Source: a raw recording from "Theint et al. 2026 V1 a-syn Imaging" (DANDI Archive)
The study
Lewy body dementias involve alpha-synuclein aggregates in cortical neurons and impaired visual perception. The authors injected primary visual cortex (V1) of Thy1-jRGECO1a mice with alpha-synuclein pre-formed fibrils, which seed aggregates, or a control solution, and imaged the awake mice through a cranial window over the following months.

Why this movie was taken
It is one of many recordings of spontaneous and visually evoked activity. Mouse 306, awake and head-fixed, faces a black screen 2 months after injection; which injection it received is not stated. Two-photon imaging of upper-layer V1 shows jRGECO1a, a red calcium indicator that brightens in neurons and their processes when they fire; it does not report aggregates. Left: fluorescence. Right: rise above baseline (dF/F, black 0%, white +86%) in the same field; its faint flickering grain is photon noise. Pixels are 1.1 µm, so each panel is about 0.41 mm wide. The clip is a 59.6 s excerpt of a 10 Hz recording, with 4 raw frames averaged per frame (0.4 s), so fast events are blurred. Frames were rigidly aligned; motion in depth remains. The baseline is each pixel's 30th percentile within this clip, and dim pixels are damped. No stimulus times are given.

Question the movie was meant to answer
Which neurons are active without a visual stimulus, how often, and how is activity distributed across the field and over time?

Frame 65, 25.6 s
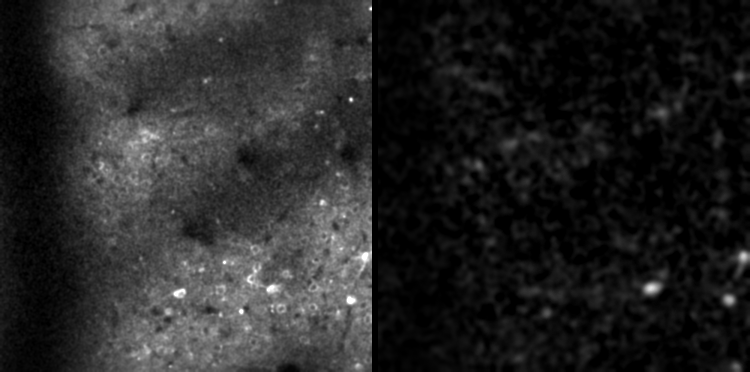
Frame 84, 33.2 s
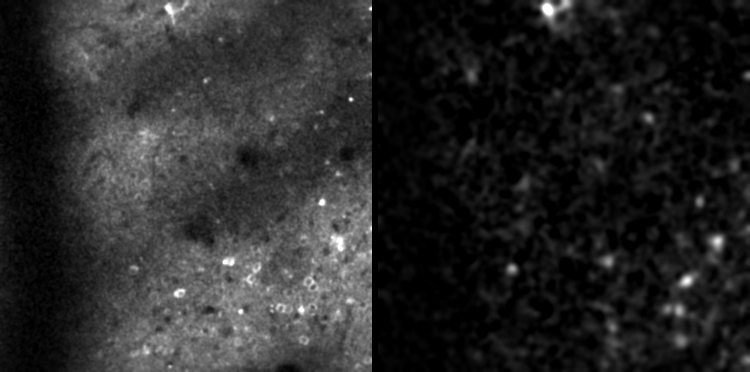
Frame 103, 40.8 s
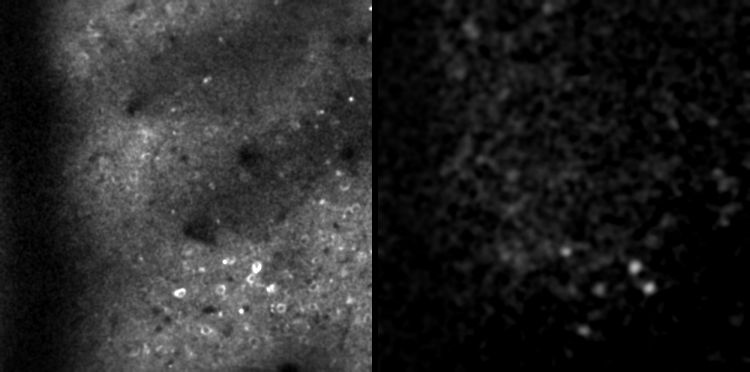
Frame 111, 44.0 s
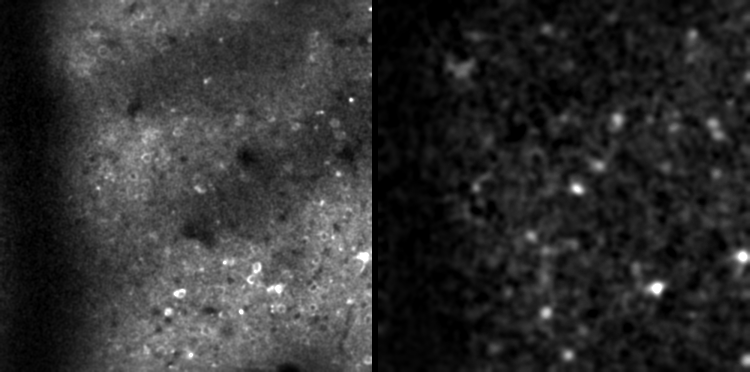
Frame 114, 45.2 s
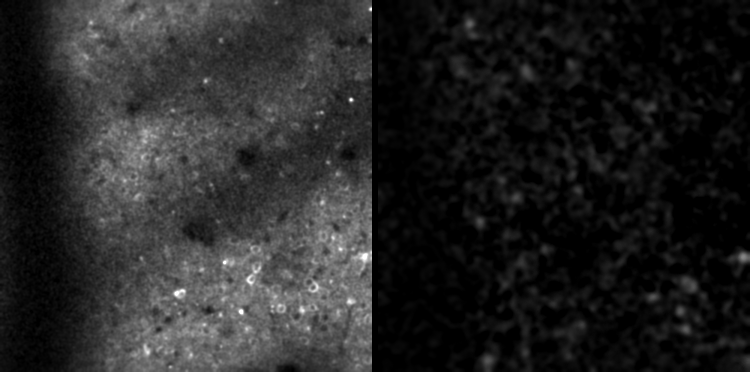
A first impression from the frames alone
The few cells still raised in the deepest silence belong to the group that takes over a few seconds later. Seen: at 30.4 s neuropil and nearly all somata drop out, but faint spots remain at the shadow ring near the far edge and at the dark-margin soma. From about 33 to 39 s these same two cells are among the dominant active cells, while the usual leader (the touching pair's upper ring) is nearly quiet. The notes treat the silence and the alternate group as separate events. Inference: the silence may mark a switch between network states, with the next group already driven while input to the rest is withdrawn. Alternative: a small axial or tilt shift at 30.4 s dims most tissue and favours these cells. With only a few survivors, chance overlap is possible.

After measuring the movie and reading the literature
Cells lit through a pause were already active
In one 0.4-second dip of glow across the imaged field, the six brightest remaining cells had all been active in the seconds before, and although four of them were among the leading cells a few seconds later, nothing here shows that the pause switches activity to a new group.

What could not be tested comes first. There is no raw 10 Hz data, z-stack, pupil or running record, so the cause of the dip is inferred, and everything below concerns one event in one mouse.

The first reader saw that in the darkest frame two cells still glowed, and that both were among the leading cells a few seconds later. The pixels agree. Frame 77 is the dimmest of 150, 130 of 133 cells are dimmer than one frame earlier, and the two brightest spots are the dark-margin soma and the shadow ring, well above noise. They rank third and second in frames 83-98. 'Silence' is partly display: tissue falls 6.5% below baseline and the panel shows that as black.

The dip is probably a withdrawal of neuropil activity. Ten unsaturated static puncta do not dim on average (1.03, where a gain drop predicts 0.90), although six of the ten are slightly below 1 and the dark margin falls with the tissue. Fine structure gives no sign of a depth step.

The proposed switch of network state is not supported. All six brightest survivors had been active in frames 71-76, against 35 of 133 cells at that level. Straight after the dip only one of the six, the ring, was in the top six, while the pair's upper ring ranked third. The dark-margin soma went to baseline for six frames before refiring. Over all cells, brightness at frame 77 has no rank relation to later activity (0.01).

Some results lean the other way. Four of the six survivors are in the later top six, against 1.3 expected (p=0.01, uncorrected). Activity in frames 71-76 shares only two cells with it, and frame 77 keeps a partial correlation of 0.23 beyond that earlier activity. Yet the other two survivors rank 92 and 133 later, and frame 73, before the dip, predicts the later group better by Pearson (0.48 against 0.41). Over six separate troughs, overlap does not exceed the null in the main clip (p=0.29) or in four other movies (p=0.10-0.87).

Best explanation: a short dip interrupted bouts already under way, so those cells stood out against the dark, and some later had a longer bout. The ring and dark-margin soma do not correlate outside this period (0.00), so a stable assembly is not shown, though the dark-margin soma and one other survivor correlate weakly (0.26-0.30). The nearest paper opened describes recurring co-active groups in spontaneous V1 activity. The source paper could not be read.

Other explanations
Cells:
1) Switch of network state, next group already driven in the silence: about 5%. For: 4 of 6 overlap, seen in only 2 of 106 frames tested. Against: only 1 of 6 leads straight after; no relation over all cells; no excess across troughs in 5 movies.
2) Stable assembly of these cells: about 8%. For: ring-dark-margin correlation 0.39 over the clip; dark-margin and y9 x169 correlate 0.26 outside f71-103 and 0.30 in the gratings movie. Against: ring-dark-margin is 0.00 outside f67-103 and 0.17 in the gratings movie.
3) Chance overlap alone: about 12%. Event chosen as the deepest trough, the ring is the most active cell; p is 0.005-0.12 by list size.
Cause of the dip:
4) Gain or laser drop: about 7%. For: the dark margin falls too (0.94), and tissue texture scales with brightness (0.94 at f77; correlation 0.88 over the clip), as gain would do, though active neuropil and scatter can also do this. Against: 10 unsaturated puncta average 1.03 at f77 (SD over frames 0.055), where a gain drop predicts 0.90; their slope on tissue brightness is -0.15 +/- 0.11, where gain predicts 1. Individually 6 of 10 are below 1 (0.91-1.19). My first version of this test was weakened by display-saturated puncta (36 of 98 saturate), which cannot dim.
5) Depth or tilt shift: about 8%. Against: fine structure at f77 correlates 0.86 with the template (clip mean 0.835, SD 0.012); before/after 0.944 against 0.954 for two other blocks. No z-stack.

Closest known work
PMC8376248 (opened at passages), the nearest: co-active groups of layer 2/3 V1 neurons recur in spontaneous activity of awake mice, some stable, some transient. Same: a few cells are co-active again without a stimulus. Differs: GCaMP6, days to weeks; the passages read contain no test of survivors in a field-wide dip. Left as new: one event, with no predictive rule.
PMC6181368 (opened at passages): Thy1-jRGECO1a half-decay 110-180 ms; kinetics only.
PMC8643497 (opened at passages): more spontaneous activity in layer 2/3 somatosensory cortex after striatal fibrils; pairwise correlation raised only during whisking. Different region and question.
PMC5766587 (abstract opening only): slow anti-correlated groups in isolated mouse cortex, recorded with electrodes.

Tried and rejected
Rank correlation of each frame with activity 6-21 frames later: f77 is ordinary (0.01; clip mean 0.07, SD 0.12); Pearson too (15% of frames do as well). Outside f80-102 only f73 and f77 share 3 or more cells with the later group. The autoregressive residual gives r=0.14, and -0.03 without the two cells. My first reading of the 15 deepest frames per movie is replaced: neighbouring frames were counted as separate troughs, and in mouse 284 trough overlap (0.87) was above the all-frame mean (0.60), in both time directions. The a check puncta test is replaced by unsaturated puncta. The same-mouse 3-month movie did not match this field (correlation 0.11); the gratings movie did (0.956).
Processing: 4-frame averaging blurs the dip to 0.4 s and can hide sub-frame motion; the 30th-percentile baseline and black floor make a 6.5% fall look like full silence; local neuropil subtraction can lift survivors; 'deepest' holds only for this excerpt of 600 of 3000 frames. None of these alone explains two spots also present in absolute dF/F.

